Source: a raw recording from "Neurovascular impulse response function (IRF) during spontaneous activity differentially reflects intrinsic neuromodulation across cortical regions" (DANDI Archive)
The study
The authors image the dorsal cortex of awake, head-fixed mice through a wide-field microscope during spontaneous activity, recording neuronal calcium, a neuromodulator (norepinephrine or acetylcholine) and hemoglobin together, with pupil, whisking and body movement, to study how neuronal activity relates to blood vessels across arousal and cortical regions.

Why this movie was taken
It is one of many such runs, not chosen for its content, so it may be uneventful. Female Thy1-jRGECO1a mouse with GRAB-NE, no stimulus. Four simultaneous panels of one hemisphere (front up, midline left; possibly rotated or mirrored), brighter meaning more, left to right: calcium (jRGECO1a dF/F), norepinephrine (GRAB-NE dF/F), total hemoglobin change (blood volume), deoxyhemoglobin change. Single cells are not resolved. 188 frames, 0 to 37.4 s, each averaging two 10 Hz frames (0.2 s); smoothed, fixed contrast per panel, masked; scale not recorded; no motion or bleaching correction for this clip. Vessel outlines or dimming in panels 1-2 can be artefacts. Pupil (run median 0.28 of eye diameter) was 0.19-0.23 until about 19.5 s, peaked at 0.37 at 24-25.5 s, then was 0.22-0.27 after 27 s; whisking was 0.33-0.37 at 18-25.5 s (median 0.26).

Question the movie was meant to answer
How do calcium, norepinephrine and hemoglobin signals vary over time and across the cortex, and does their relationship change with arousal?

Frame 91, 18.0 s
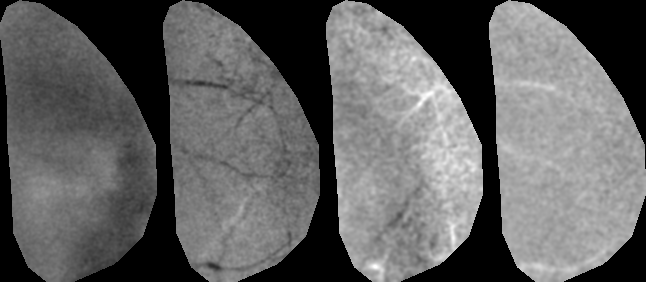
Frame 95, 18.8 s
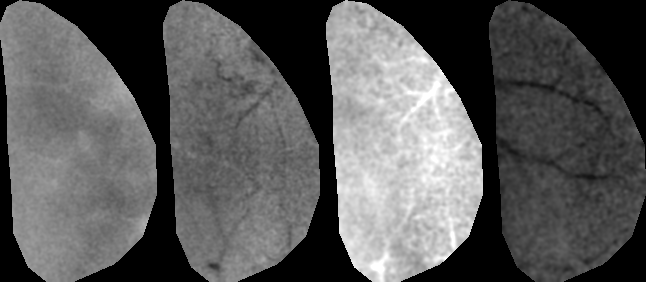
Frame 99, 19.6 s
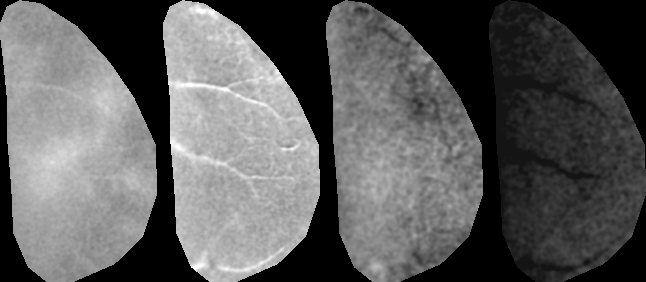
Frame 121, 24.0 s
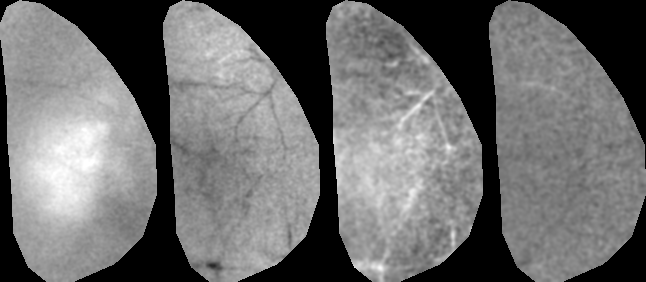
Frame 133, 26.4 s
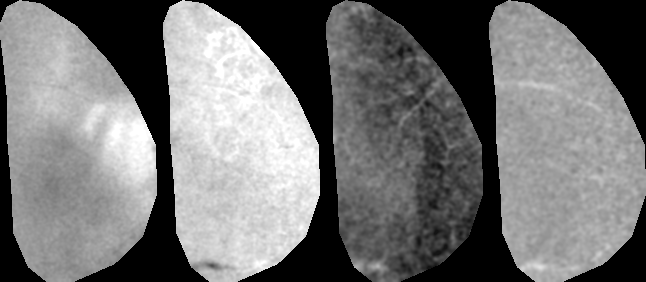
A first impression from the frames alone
Pial arteries switch to a lasting dilated state around arousal, even while surrounding tissue loses blood. Up to 17.0 s lateral branches usually appear dark when tissue blood is low (1.0, 6.2, 10.6, 17.0 s). From 17.6 s the anterolateral tree is bright for most of the next 16 s (faint or lost at 19.6-20.2 and 32.0 s), including when the tissue around it is blood-poor (22.4, 26.4, 26.6, 28.8 s). It darkens again only by about 34.2 s. So surface arteries and tissue blood can move in opposite directions, and the artery state outlasts the pupil peak by about 9 s. The notes follow each dilation separately but do not describe this slow state. Inference: a long-lasting tone change in conduit arteries, with arterioles or capillaries downstream cycling separately, perhaps constricted by norepinephrine. Slow lateral or focal drift of the brain could also reverse vessel contrast.

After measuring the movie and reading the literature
Surface arteries slowly gain blood over tissue
In one 37-second clip the brain's surface arteries slowly gained blood relative to nearby tissue, starting before the mouse became aroused, with an extra temporary rise around arousal in most of them, but a lasting arousal-triggered switch was not shown and did not appear in five other clips.

What cannot be claimed comes first. Vessel diameter, raw reflectance and the rest of this run were not available, and the arousal test failed: artery contrast does not follow the pupil better than phase-randomised traces (p 0.18-0.65). Cause and mechanism are untested.

The brightening itself is real. Artery minus neighbouring tissue was higher at 17.6-33.8 s than before in 4 of 4 artery groups, by 0.25-0.47 uM against texture noise of about 0.1. Cross-profiles stay centred, so lateral drift is not the cause.

It is not a switch at 17.6 s. With tissue regressed out, contrast was already rising before 17.4 s in 4 of 4 groups (p 0.018 or less), and the anterolateral tree was bright in several earlier spells. A ramp beats the proposed step in 4 of 4. However, a ramp is not the whole story: 3 of 4 groups gain an extra brightening at about 20.8 s, near the pupil rise, which in the anterolateral and lateral groups lasts to 30.4 s. That speaks for the first reader, but the window was searched for afterwards.

Opposite movement is half right. Two of the four cited blood-poor frames have arteries above and tissue below baseline; in the other two both are below. Raw artery and tissue traces correlate at 0.94-0.97, but artery pixels contain tissue too. The artery-specific part is only loosely coupled to tissue in the anterolateral and lateral groups (r 0.29 and 0.18).

In other clips, arterial contrast rises with the pupil in 3 of 4, beyond tissue in 2 of 4, and not in the same mouse; none of 5 shows a state outlasting arousal. Slow shifts of similar relative size occur in all five. Norepinephrine is low while arteries stay bright at 27-31 s, and its panel mirrors hemoglobin.

Processing matters. Wide-field pixels integrate over depth, and smoothing mixes artery with tissue; two-frame averaging hides lags under 0.2 s. Bright and dark are relative to the authors' baseline, so a sign change need not be a change of state. The clip is 37 s of 600 s, drawn from the half with most pupil variation. These could make a slow drift look like a switch, but not the centred artery profile.

The best reading (inference) is ordinary pial dilation on a slow arterial or baseline drift. The nearest paper opened, PMC4922613, already notes pupil-related weights that differ between vessels and nearby pixels. Only the time course in one clip is left as new. The source's abstract does not mention it; the paper was not found.

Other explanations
1) Arousal-triggered lasting conduit-artery tone state. For: extra window 20.8-30.4 s in AL and lateral, beyond tissue and early ramp. Against: rise precedes pupil in 4 of 4; pupil p 0.18-0.65; window post hoc; 0 of 5 other clips; posterior differs. About 13%.

2) NE constricts downstream vessels, leaving arteries relatively bright. For: GRAB-NE high and tissue HbT low relative to calcium at 19.4-27 s. Against: contrast about zero or below at 19.4-21 s when NE is highest in the AL ring; still high at 27-31 s when NE is low. The NE panel carries a hemoglobin imprint (artery contrast r -0.97; tissue NE vs HbT r -0.68), so this cannot be tested cleanly. About 8%.

3) Focus, baseline or optical crosstalk. For: vein HbT contrast moves opposite here (r -0.62), which could reflect oxygenation crosstalk as well as physiology; the relation is inconsistent in the other clips (-0.32 to +0.65). Against: veins and arteries should share a focus change; vein HbT vs HbR contrast r only -0.29. Raw reflectance is needed. About 12%.

4) Lateral drift. Against: centred even profiles. About 2%.

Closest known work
Nearest: PMC4922613 (opened at passages). Global hemodynamics in awake mouse visual cortex correlate with pupil, and pilot pixel fits gave 'strong differences in fitted weights between the blood vessels and the nearby pixels'. Same: pupil-linked signal differing between vessels and neighbours. Left as new: only the time course here, an artery-specific slow rise that starts before the pupil, in one clip.

PMC7556878 (opened at passages): rapid pial dilation with locomotion, cites sustained dilation during locomotion. Differs: two-photon, during behaviour.

PMC7758068 (opened at passages): arterioles dilate with whisking duration and ramp over tens of seconds in REM; pial and penetrating arterioles behave alike. Differs: sleep, no artery-tissue dissociation.

PMC11931294 (opened at passages): locomotion HbT by artery, vein and tissue. Same compartments; differs: locomotion-locked.

PMC12361817 (opened at passages): intermittent vasomotion strongest in arterial walls, high and low periods about 83 s. Differs: oscillation amplitude by speckle imaging.

PMC9941497 (opened at passages): pial constriction on awakening. Opposite sign.

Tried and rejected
Lateral drift: rejected. A switch at 17.6 s: ramp better in 4 of 4, though AL is equally fitted by a free step at 9.4 s. A pure ramp: insufficient in 3 of 4 groups, which need an extra window from 20.8 s. Raw artery-tissue co-movement as proof of coupling: given up, because artery pixels include tissue. Artery leading tissue: zero lag at 0.2 s for the full artery signal. Pupil link: not significant in the main clip, low power with one excursion. NE regression: not clean. Long-lag slow correlations: not used. Automated vessel masks in other clips include double-edged vessels, so those values are approximate. Not possible here: vessel diameter, raw reflectance registration, the rest of the 600-s run. Positive control: the same measure finds pupil-linked brightening in 3 other clips.

